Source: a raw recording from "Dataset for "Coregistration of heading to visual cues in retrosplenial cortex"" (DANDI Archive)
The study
The authors image calcium activity in posterior dysgranular retrosplenial cortex of awake, head-fixed mice in a round, air-floated chamber with visual cues on its wall. They ask how this cortex relates the sense of heading to visual landmarks.

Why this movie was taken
It is one of many recordings, not chosen for what it shows. A motor turns wall and floor around male mouse SKKS100 (Slc17a7-Cre, TITL-GCaMP6s); this is the first rotation block, lit according to the protocol. One two-photon panel (920 nm) shows excitatory neurons; GCaMP6s brightens when calcium rises with firing. Heading relative to the chamber starts at 347 degrees and increases about 29 degrees every 1.5 s; full turns are completed at 18.2, 36.6 and 55.1 s. Cue positions were not recorded. The clip covers 0 to 59.6 s of a longer recording: 150 frames, each averaging four raw frames (0.4 s), timed at 10 raw frames/s as in the paper, although the file states about 20. Pixels are 1.36 µm (field about 650 µm). Sideways motion was corrected by rigid shifts, but focus shifts remain; the image is slightly smoothed, cropped, shown at fixed contrast, and may be rotated or mirrored. Bleaching is uncorrected.

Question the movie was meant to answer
Does the activity of individual neurons vary with heading relative to the chamber, and, if so, how consistently across turns?

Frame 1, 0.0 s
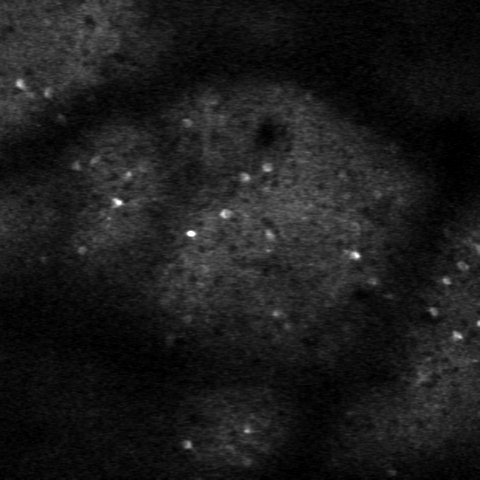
This patch of posterior dysgranular retrosplenial cortex holds excitatory neurons embedded in a mesh of dendrites and axons, with blood vessels running above and through it. From other work, retrosplenial cortex receives head-direction signals from the anterior thalamus and visual signals from visual cortex, so it is well placed to anchor the sense of heading to landmarks. Here the head stays fixed while wall and floor turn, so the vestibular organs should report no head rotation. A neuron that follows heading must rely on visual cues, or on contact with and stepping on the moving floor. Firing opens calcium channels and GCaMP6s brightens, but its signal takes a second or more to fade, which would smear a response over a few tens of degrees.

At 347 degrees, a sparse set of cell bodies stands out from the diffuse neuropil glow, and some show a dimmer centre, as expected when the sensor is kept out of the nucleus. Small dark spots are probably nuclei or unlabelled or quiet cells; the broad dark bands are probably shadows of surface vessels, hiding neurons beneath. The brightest small cells may be firing, or may simply hold much sensor or resting calcium. One frame cannot separate these; repeated turns can.

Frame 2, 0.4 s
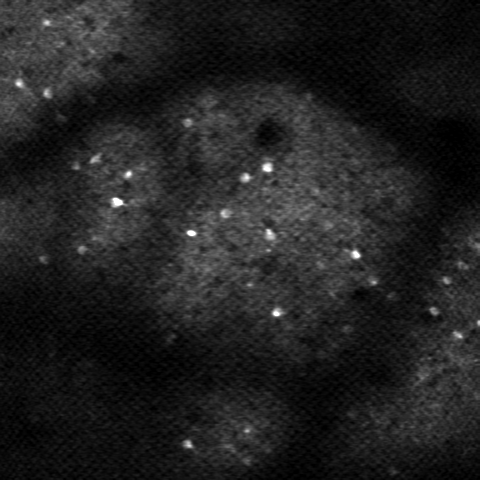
The whole imaged tissue brightens in one step as heading moves only about 8 degrees, to roughly 355, so a shift of the focal plane probably explains much of what several excitatory neurons appear to do. The neuropil between cells gains about a fifth, and its texture and the outline of the dark round gap change. Some cells gain far more. One low in the central patch, nearly dim before, about triples. One of the paired cells below the gap and a small cell across the central shadow roughly double, and one in the corner patch rises from near background. Burst firing can lift GCaMP6s this fast, so calcium may add to refocusing in these cells.

The response is not shared by all: the paired cell's partner, about 35 µm away, gains less, a nearby cell dims a little, and the brightest compact cell hardly changes, so its glow may be mostly resting signal. If the largest gains come from neurons that prefer headings near north-zero, they should recur near 18, 37 and 55 s.

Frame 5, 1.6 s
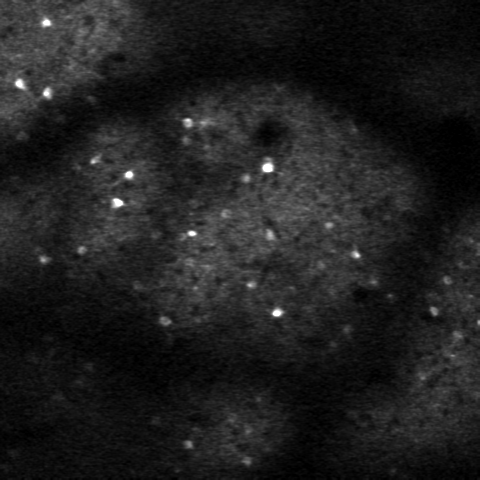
Neighbouring excitatory neurons now move in opposite directions as heading passes north and reaches about 18 degrees. Of the pair below the dark gap, the cell nearer the gap climbs and stays bright, while its partner fades steadily over about 1.2 s, a pace that fits GCaMP6s decay once firing stops. Two more cells in the central patch and one in the patch below also dim. Meanwhile a cell near the patch's upper edge and those in the far corner patch brighten, and a faint ring emerges at its lower edge, probably cytoplasm around a sensor-free nucleus. The low central cell remains bright, so it is either still firing or has simply come into focus.

Such a handover could reflect neurons with different preferred headings. However, the neuropil texture and gap outline also keep changing, so a gradual focus drift could reveal some cells and lose others. True heading responses should recur near 20, 38 and 57 s.

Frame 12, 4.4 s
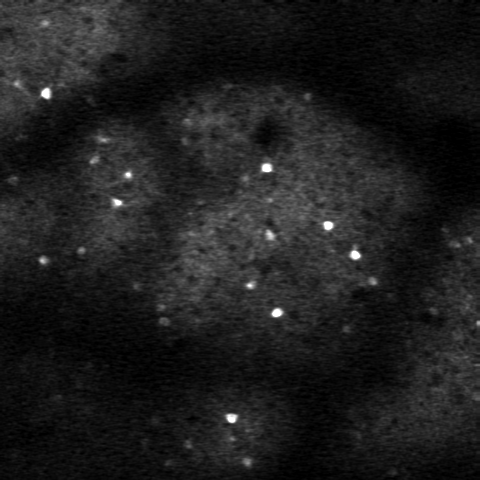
Different excitatory neurons are becoming active in turn as heading moves from about 18 to 72 degrees. In the central patch, one cell climbs from about 25 degrees, and a neighbour roughly 55 µm away is strongly bright by about 49. Then a cell in the lower patch, at first lost in the neuropil, lights up within about 0.8 s, near 50 to 65 degrees. Its darker-topped outline suggests calcium-filled cytoplasm beside a nucleus.

Others decline: the cell near the central patch's upper edge and one at its left side fade, as do two in the far corner patch, while a third there brightens. The gap and the lower-patch neighbours change little, so firing is now a better explanation than focus drift for the largest rises. The low central cell stays bright across more than 70 degrees, so it is broadly active or rich in resting signal.

Heading tuning predicts the three rises will repeat near 20–22, 39–41 and 57–59 s; spontaneous bursts need not.

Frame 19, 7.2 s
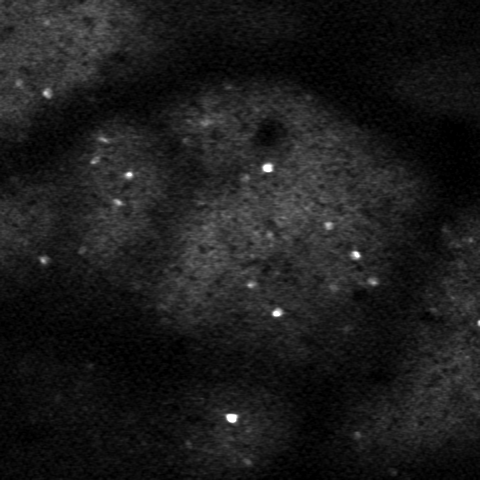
Several neurons are falling silent as heading moves from about 72 to 126 degrees, and they do so at different times. Of the two active neighbours about 55 µm apart in the central patch, the first fades from about 5.2 s and has lost about half its signal by 7.2 s. This pace fits calcium being cleared and GCaMP6s unbinding after firing stops. The second begins to weaken only in the last few frames, while the lower-patch cell remains strongly bright, probably still firing. A smaller central cell fades gradually too, as do the far corner-patch cell that had risen and one across the central shadow.

Few cells replace them: a faint one emerges in the central patch from about 6.4 s, and one cut off by the field edge brightens. The gap's outline sharpens, so focus still shifts, but the staggered fading beside steady cells favours changes in firing. Heading tuning predicts the first neighbour will fade again near 24 and 42 s.

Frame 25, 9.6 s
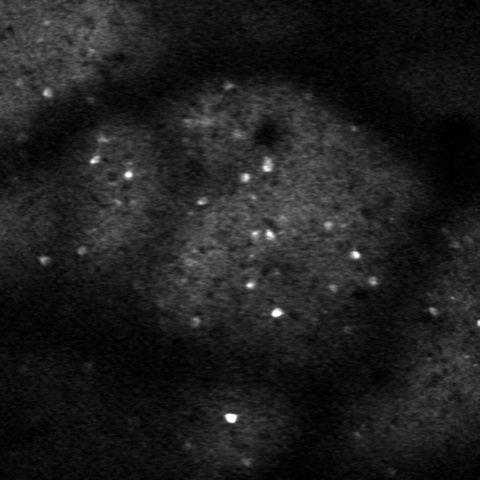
A different group of excitatory neurons seems to be turning on as heading moves from about 126 to 173 degrees, but a focus shift probably contributes. Below the dark gap, the cell nearer the gap dims from about 8.8 s while its partner brightens steadily, reversing their earlier handover. Two cells about 20 µm apart in mid-patch rise over more than a second, one of them probably the faint cell noted before. Others appear along the patch's left and upper edges, and one across the central shadow fades.

Against a purely neural explanation, the fading cell changes from a compact spot to a taller shape, the gap outline softens and a ring reappears at the patch's lower edge. The partner, also bright near 355 degrees, is therefore not yet shown to have one preferred heading. The low central and lower-patch cells stay bright, as does the second of the 55 µm neighbours, so its earlier weakening was not a lasting decline. Heading tuning predicts these rises again near 27–28 and 45–46 s.

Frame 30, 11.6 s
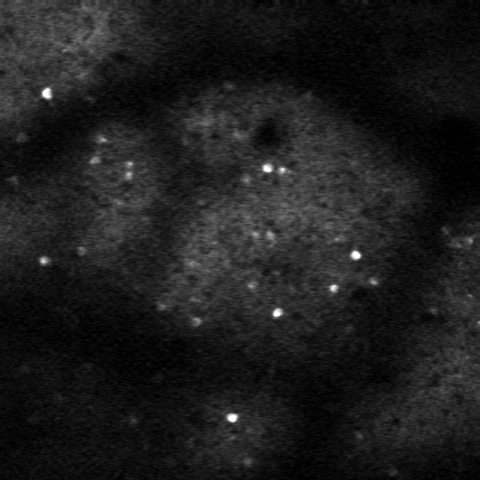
Activity passes to another set of neurons as heading moves from about 173 to 212 degrees, and most of the recently recruited cells fall silent. The two mid-patch cells fade gradually, as do the partner below the dark gap and several others in and around the central patch, a pace that fits GCaMP6s decay after firing stops. Beside the fading partner, the gap-side body brightens from about 10.8 s. Its upper lobe fades as the lower one flares, so the taller shape I attributed to refocusing may have been two abutting cells. A neighbour about 20 µm away then appears abruptly in the last frame.

A corner-patch cell rises by 10.4 s, and a cell in the right of the central patch, faint until now, climbs from 10.8 s. The second of the 55 µm neighbours also regains full brightness from about 185 degrees, whereas the first keeps fading and is nearly lost. The second is therefore strongly lit over two ranges of heading in one turn. Shifting neuropil texture still leaves room for focus drift, but opposite changes so close together favour firing. Heading tuning predicts recurrence near 29–30 and 47–48 s.

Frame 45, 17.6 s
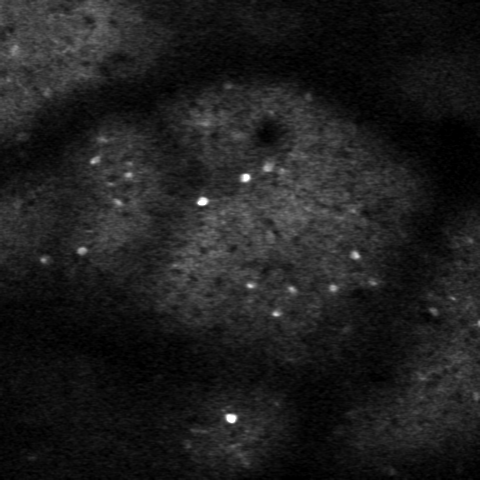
Firing passes from the gap-side neuron to its partner about 35 µm away as heading moves from about 212 to 335 degrees. The partner climbs from about 13.6 s and stays bright, while the gap-side cell dims mainly after 14.4 s. Another neuron toward the central shadow emerges at 14.4 s, near 270 degrees, and is strongly lit by 15.6 s. The small neighbour beside the gap-side bodies fades by about half and then flares again near 281 degrees, so it has already been active at two well-separated headings. The corner-patch cell and the second of the 55 µm neighbours decline. Opposite, local changes with a fairly stable gap outline favour firing over refocusing.

The partner was also bright near the 347-degree start, so its return hints at heading tuning, but it rose at 126–173 degrees too. Two preferred headings or unrelated bursts could explain this. The lower-patch cell remains bright almost all the way round from 50–65 degrees, arguing against narrow tuning, though display saturation could hide modulation. The low central cell dims, so its glow may not be purely resting signal. Tuning predicts the 270–293 degree rise again near 33–34 and 51–52 s.

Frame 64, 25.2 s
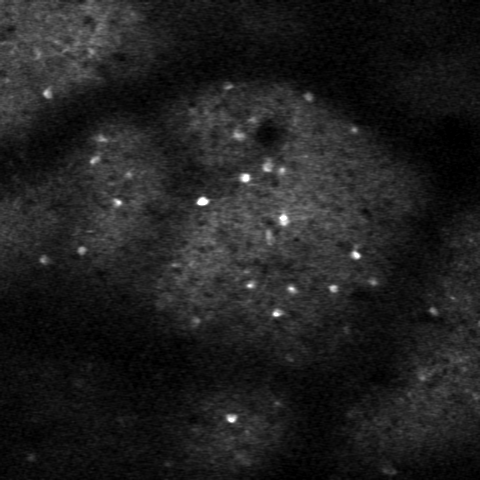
Several neurons repeat their first-turn behaviour as heading runs from about 335 through north to 124 degrees, but others do not. The second of the 55 µm neighbours strengthens again near 47 degrees, within about 10 degrees of its first-turn rise. A neuron across the central shadow is bright from about 25 to 120 degrees, and the corner-patch cell from just past north to about 110, both overlapping their first-turn activity. The partner below the dark gap dims between about 8 and 40 degrees, again past north, but recovers by about 86, some 70 degrees earlier than before.

Other cells argue against tuning. The first 55 µm neighbour stays dark. The lower-patch cell, dim near north in the first turn, now stays bright, as does the cell that appeared at 270–293 degrees. The small neighbour beside the gap-side pair lights near 16 degrees, far from its earlier headings. A mid-patch neuron that was silent last turn builds from about 53 degrees to strong brightness by 94.

Several cells dim together near 20 s as the tissue texture changes, suggesting a focus shift; movement tied to the rotation could mimic tuning.

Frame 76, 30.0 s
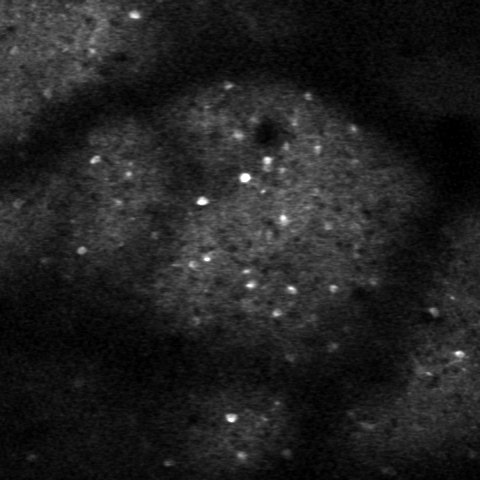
Part of the active group gives way to other neurons as heading moves from about 124 to 215 degrees, and the first-turn sequence largely fails to repeat. The prominent mid-patch neuron fades from about 26.8 s, over a second or more as GCaMP6s should when firing slows. The two nearby cells that rose at 126–173 degrees last turn stay dim, against the prediction. The second of the 55 µm neighbours fades too and does not recover near 200 degrees as it did before, as does the neuron across the central shadow. The small cell beside the gap-side pair flares between about 140 and 165 degrees and fades by 200, yet another heading for it. Meanwhile a new cell in the corner patch strengthens by 27.6 s, well away from the earlier corner responder, and a cell beyond the central patch's lower right lights abruptly near 170 degrees.

The partner below the dark gap argues against a fixed 124–212 degree cycle: it dimmed near 212 degrees before, but now stays bright. In the gap-side pair the upper body rises from about 132 degrees and ends brighter than the lower. Several cells dim together at 29.2 s and partly recover at 30.0 s, so a brief focus shift probably exaggerates the losses.

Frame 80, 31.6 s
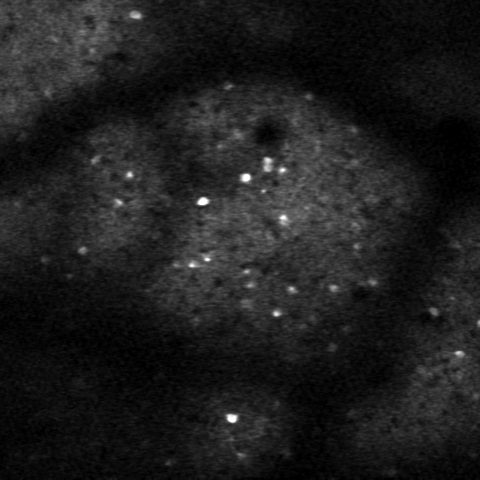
Two neighbouring responses below the dark gap return as heading moves from about 215 to 246 degrees. In the gap-side pair, the lower body brightens by 30.4–30.8 s toward the level of the upper one. Then the small cell about 20 µm away climbs over 0.8 s and stays lit at 31.6 s. Both had flared near 200–217 degrees in the first turn. On its own that match would suggest heading-related firing, but the small cell has also lit near 281, 16 and 140–165 degrees since then, so its flares come every few seconds and some must fall at similar headings by chance. The upper body does not fade this time and the partner remains bright, so the local sequence does not repeat either.

Across the central shadow, one cell dims as two others gain. In the lower central patch, two cells fade over about a second while another brightens from 30.4 s. Faint rings come and go on the patch's far side and the neuropil blurs, so a focus shift probably contributes. Heading tuning predicts the small neighbour will return near 48–50 s, and that it will be silent at most other times.

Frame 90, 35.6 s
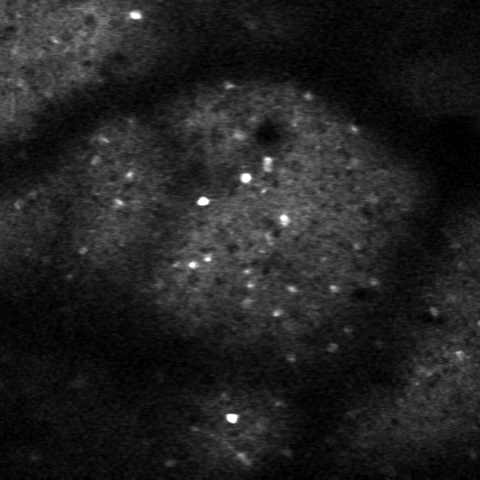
The small neuron beside the gap-side pair has probably stopped firing as heading moves from about 246 to 328 degrees. It weakens stepwise from 31.6 s and is lost in the neuropil by 34.4 s, near 304 degrees, a pace that fits calcium clearance plus slow GCaMP6s decay. In the first turn it flared near 281 degrees, so its silence here is a further mismatch. Both gap-side bodies dim and then recover by 35.6 s.

The cell that emerged at 270–293 degrees before shows no new rise, because it and the partner stay bright throughout. This argues against narrow tuning, although saturation could hide modulation. In the corner patch, one cell is bright from about 281 to 312 degrees and fades by the end, while another there gains at the end.

Several other cells, including the mid-patch neuron and one across the central shadow, dim around 32.8 s and recover by 35.6 s, when the neuropil brightens too. With faint rings appearing along the patch's lower edge, a focus shift explains this shared dip and recovery better than heading.

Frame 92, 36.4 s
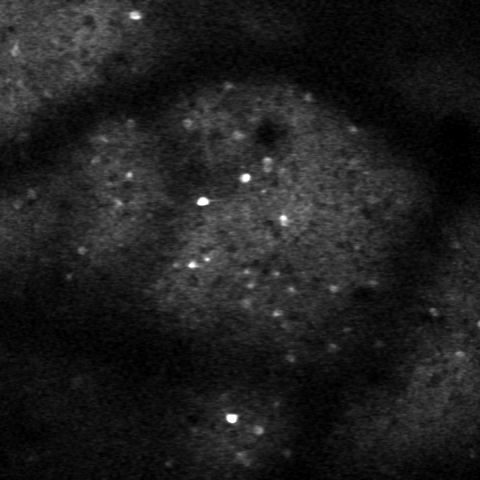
Several excitatory neurons lose signal together as heading moves from about 328 to 343 degrees, so a focus shift may explain much of this interval, with reduced firing in some cells. Both gap-side bodies fade stepwise, as do the mid-patch neuron, small cells in the lower central patch and cells across the central shadow. Over the same 0.8 s a faint ring, probably cytoplasm around a sensor-free nucleus, appears in the upper central patch, as expected if a neighbouring depth came into focus.

A small cell beside the lower-patch neuron and one in the corner patch brighten enough that firing is possible. The partner, the cell toward the central shadow and the lower-patch neuron stay very bright, though saturation could hide losses.

The partner is thus bright near 340–347 degrees in every pass so far, but it has been bright at most other headings this turn too. The more telling test is whether it dims near 38 s, just past north, as it did at 20 s.

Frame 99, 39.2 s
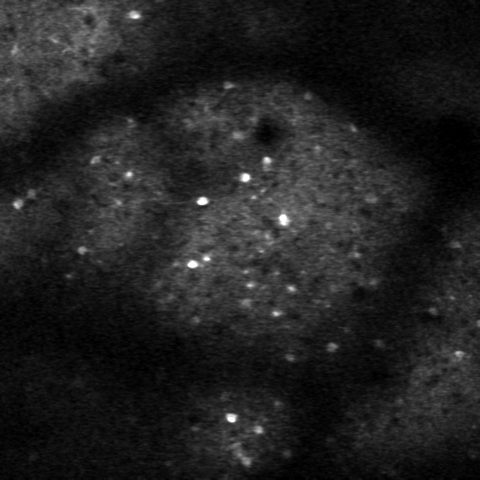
Some neurons switch on as heading passes from about 343 degrees through north to 38. A cell low in the central patch, on the side toward the central shadow, flares between 37.6 and 38.4 s (about 7–22 degrees) and stays bright, while its close neighbour changes less, so local firing is likely. A cell beyond the central shadow rises with it, and the mid-patch neuron brightens sharply at 39.2 s, near 38 degrees, earlier than its second-turn rise from 53 degrees.

The partner below the dark gap fails its test: it stays bright near 20 degrees, where it dimmed before, though saturation could hide a partial loss. The upper gap-side body strengthens from about 38.4 s. It also gained just past north at the start of the recording, but not in the second pass, so this is not a regular response.

One cell at the central patch's lower right disappears by 38.4 s and the lower-patch neuron dims somewhat. Thin processes sharpen in the corner patch and an elongated structure emerges in the lower patch, so a focus shift probably contributes to these changes.

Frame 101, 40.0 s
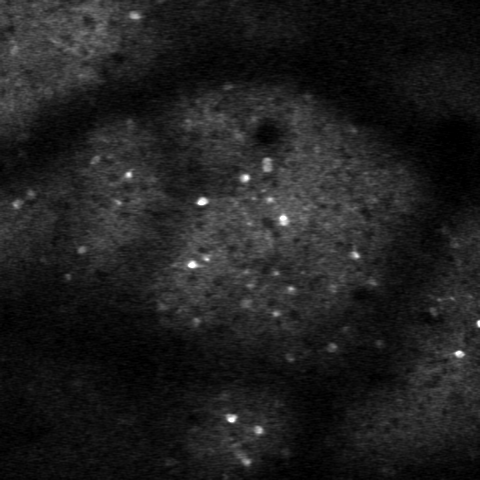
A few excitatory neurons probably start firing as heading moves from about 38 to 54 degrees, while much of the rest loses signal. The cell at the central patch's right side climbs over both steps; it is the second of the 55 µm neighbours, and it also rose near 42–50 degrees in the first turn and near 47 in the second. This is the closest recurrence of any cell so far. The cell cut off by the field edge and its corner-patch neighbour brighten by 39.6 s and stay bright, and a small cell near the mid-patch neuron emerges at 40.0 s. These rises, against the general dimming, favour calcium entry.

The partner now dims, but the upper gap-side body fades too, down to its lower neighbour's level, so this is not the earlier handover. The mid-patch neuron, small lower-central cells and upper-edge cells weaken as well, and thin processes blur in the far patch. A focus shift probably explains much of this shared loss, so the partner's dimming is weak evidence for heading tuning. A repeated shift of the tissue with rotation could also favour the recurring cell.

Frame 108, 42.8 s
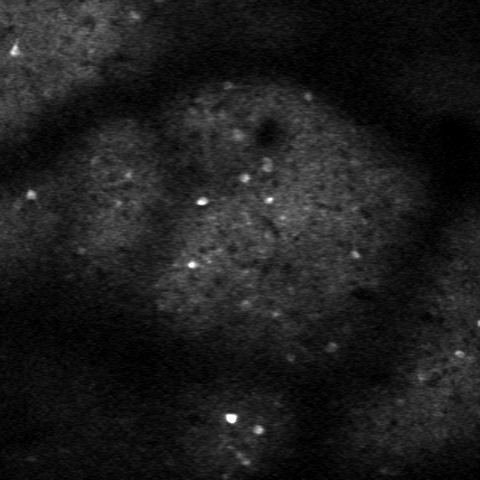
Firing probably shifts from the mid-patch neuron to the smaller cell about 33 µm away as heading moves from about 54 to 108 degrees. The small cell strengthens by 40.4 s and stays bright, while the mid-patch neuron fades over about two seconds, a pace that fits firing stopping before slow GCaMP6s decay. It was building toward strong brightness over these same headings last turn, so this reversal argues against one fixed preferred heading.

The partner below the dark gap sinks to its lowest near 86 degrees and only begins to recover. It was also dim somewhere between 20 and 110 degrees in both earlier turns, though its lowest points, near 98 and 40 degrees, do not line up closely. The second of the 55 µm neighbours peaks near 63 degrees and then dims gradually, as it did past about 100 degrees in both earlier turns.

Two more cells turn on away from the central patch: one across the central shadow near 85 degrees, then one in the far patch, its tapering outline suggesting a pyramidal soma with a process. Many small lower-central cells vanish, the upper gap-side body turns ring-like and faint somata emerge elsewhere, so a focus shift probably contributes to the losses and new arrivals.

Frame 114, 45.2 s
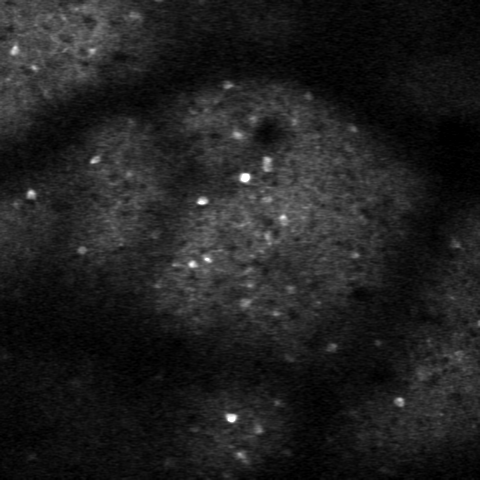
The partner neuron below the dark gap fires strongly again as heading moves from about 108 to 154 degrees. It is modest until 43.6 s, then climbs within about 0.8 s and stays very bright, a fast rise typical of renewed calcium entry. It also rose at 126–173 degrees in the first turn and had recovered by about 86 in the second, so its recovery follows its dim period each turn but at headings spread over some 60 degrees.

The small cell near mid-patch fades over about 1.6 s, as GCaMP6s should when firing slows, and the mid-patch neuron brightens only at 45.2 s, near 154 degrees, where it was weakening last turn. The cell pair that rose here in the first turn stays dim again. A corner-patch cell lights by 44.8 s, and the close neighbour of the cell that flared near 38 s brightens too.

Both gap-side bodies gain together at the end as rings and nuclear shadows sharpen in the far patch, so a focus shift probably contributes to the late rises, but less to the partner's earlier, local climb.

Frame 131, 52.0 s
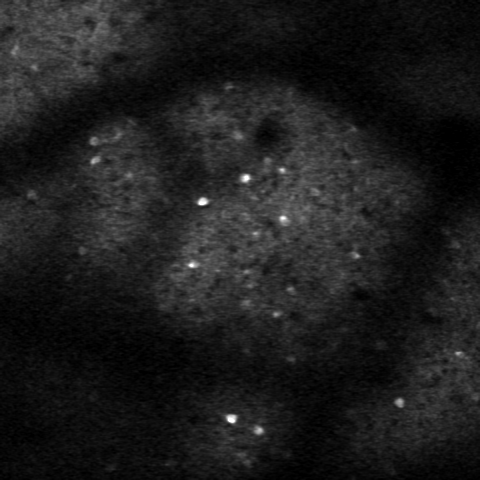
Two neurons with earlier responses become active again as heading moves from about 154 to 287 degrees. The second of the 55 µm neighbours climbs near 187–211 degrees and then fades. It also recovered there in the first turn but not in the second, so its response near 50 degrees is the more regular of the two. The small neuron beside the gap-side pair emerges near 172–180 degrees, is bright by about 195–211 and remains visible at 287. It lit near 212 and 234 degrees in the earlier turns, but also near 281, 16 and 140–165, so this return is weak evidence for tuning.

The upper gap-side body peaks near 241 degrees, then both bodies fade; the gap blurs and fibres appear in the corner patch, so refocusing may deepen that loss. The partner dips only slightly around 178–202 degrees, and the cell toward the central shadow stays bright throughout. The mid-patch neuron dims and then flares near 264 degrees, unlike its earlier responses. Across the central shadow, a cell appears by 241 degrees beside a steady neighbour, favouring firing. The close neighbour of the cell that flared near 38 s is lost by 264 degrees, while the small lower-patch cell lights up only near 280.

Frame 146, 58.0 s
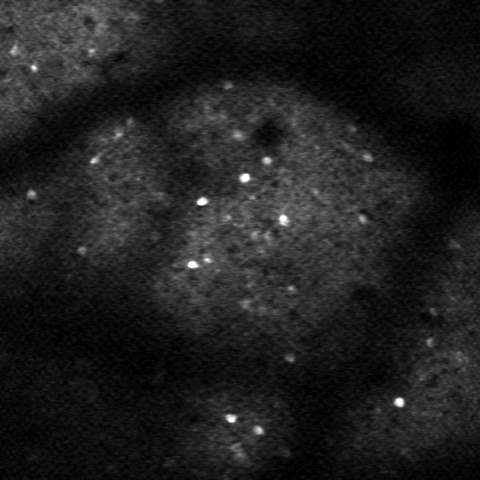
The neurons below the dark gap partly repeat earlier changes as heading moves from about 287 through north to 44 degrees. The small neighbour weakens near 302 degrees and is lost by 326, close to the heading where it was lost last turn (about 304). The gap-side neuron, probably its upper body, then emerges near 4 degrees and strengthens to 44; it gained here in the first and third passes but not the second.

The partner dips near 326 degrees but is strongly bright at 20–44, failing its near-north test again. The mid-patch neuron flares by 343–4 degrees, earlier than its rises at 38 and 53 degrees, so its firing looks loosely tied to heading at best. The cell that flared low in the patch near 38 s and its neighbour about 20 µm away brighten again, mainly between 20 and 44 degrees.

The compact cell that was brightest at the start, dark since about 5 s apart from faint gains, lights near 304–327 degrees and fades by 44. It was bright near 347 then but silent there in two turns between. Close by, cell bodies with a tapering process appear suddenly near 326 degrees and largely fade by 4. New upper-patch outlines at the same moment favour a brief focus shift, which may also help these cells appear.

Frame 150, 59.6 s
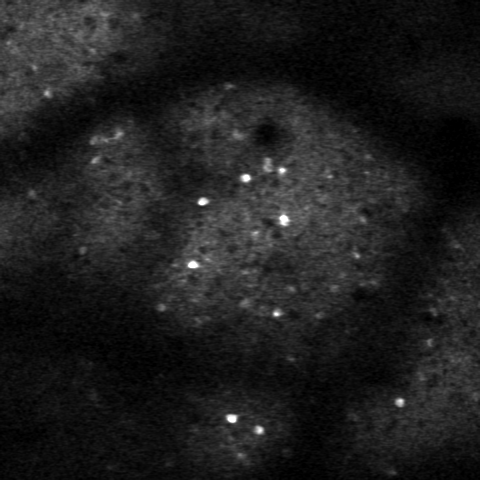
The small neuron beside the gap-side pair probably fires again as heading moves from about 44 to 75 degrees. It emerges near 52 degrees, is strongly bright by 60 and stays lit, at one more heading unlike most of its earlier ones, so its activity looks largely unrelated to heading. At the same time the original low central cell, faint for most of the last turn, lights abruptly near 60 degrees and persists, so it had not been lost from the plane for good. The second of the 55 µm neighbours begins a small rise near 60–75 degrees, slightly later and far weaker than its rises near 42–55 in the three earlier turns.

The close neighbour of the bright lower-patch-side central cell fades over about 0.8 s, as GCaMP6s should after firing stops. The mid-patch neuron stays bright, unlike its fading here last turn, and the partner, dim at some point past north in each earlier turn, and the lower-patch neuron remain bright too.

The upper gap-side body dims while a lower lobe appears, one corner-patch cell replaces another, and nuclear shadows sharpen, so refocusing contributes. Over these turns individual activity changes clearly, but only the second 55 µm neighbour rose at nearly the same heading each time, and most followed neurons did not.

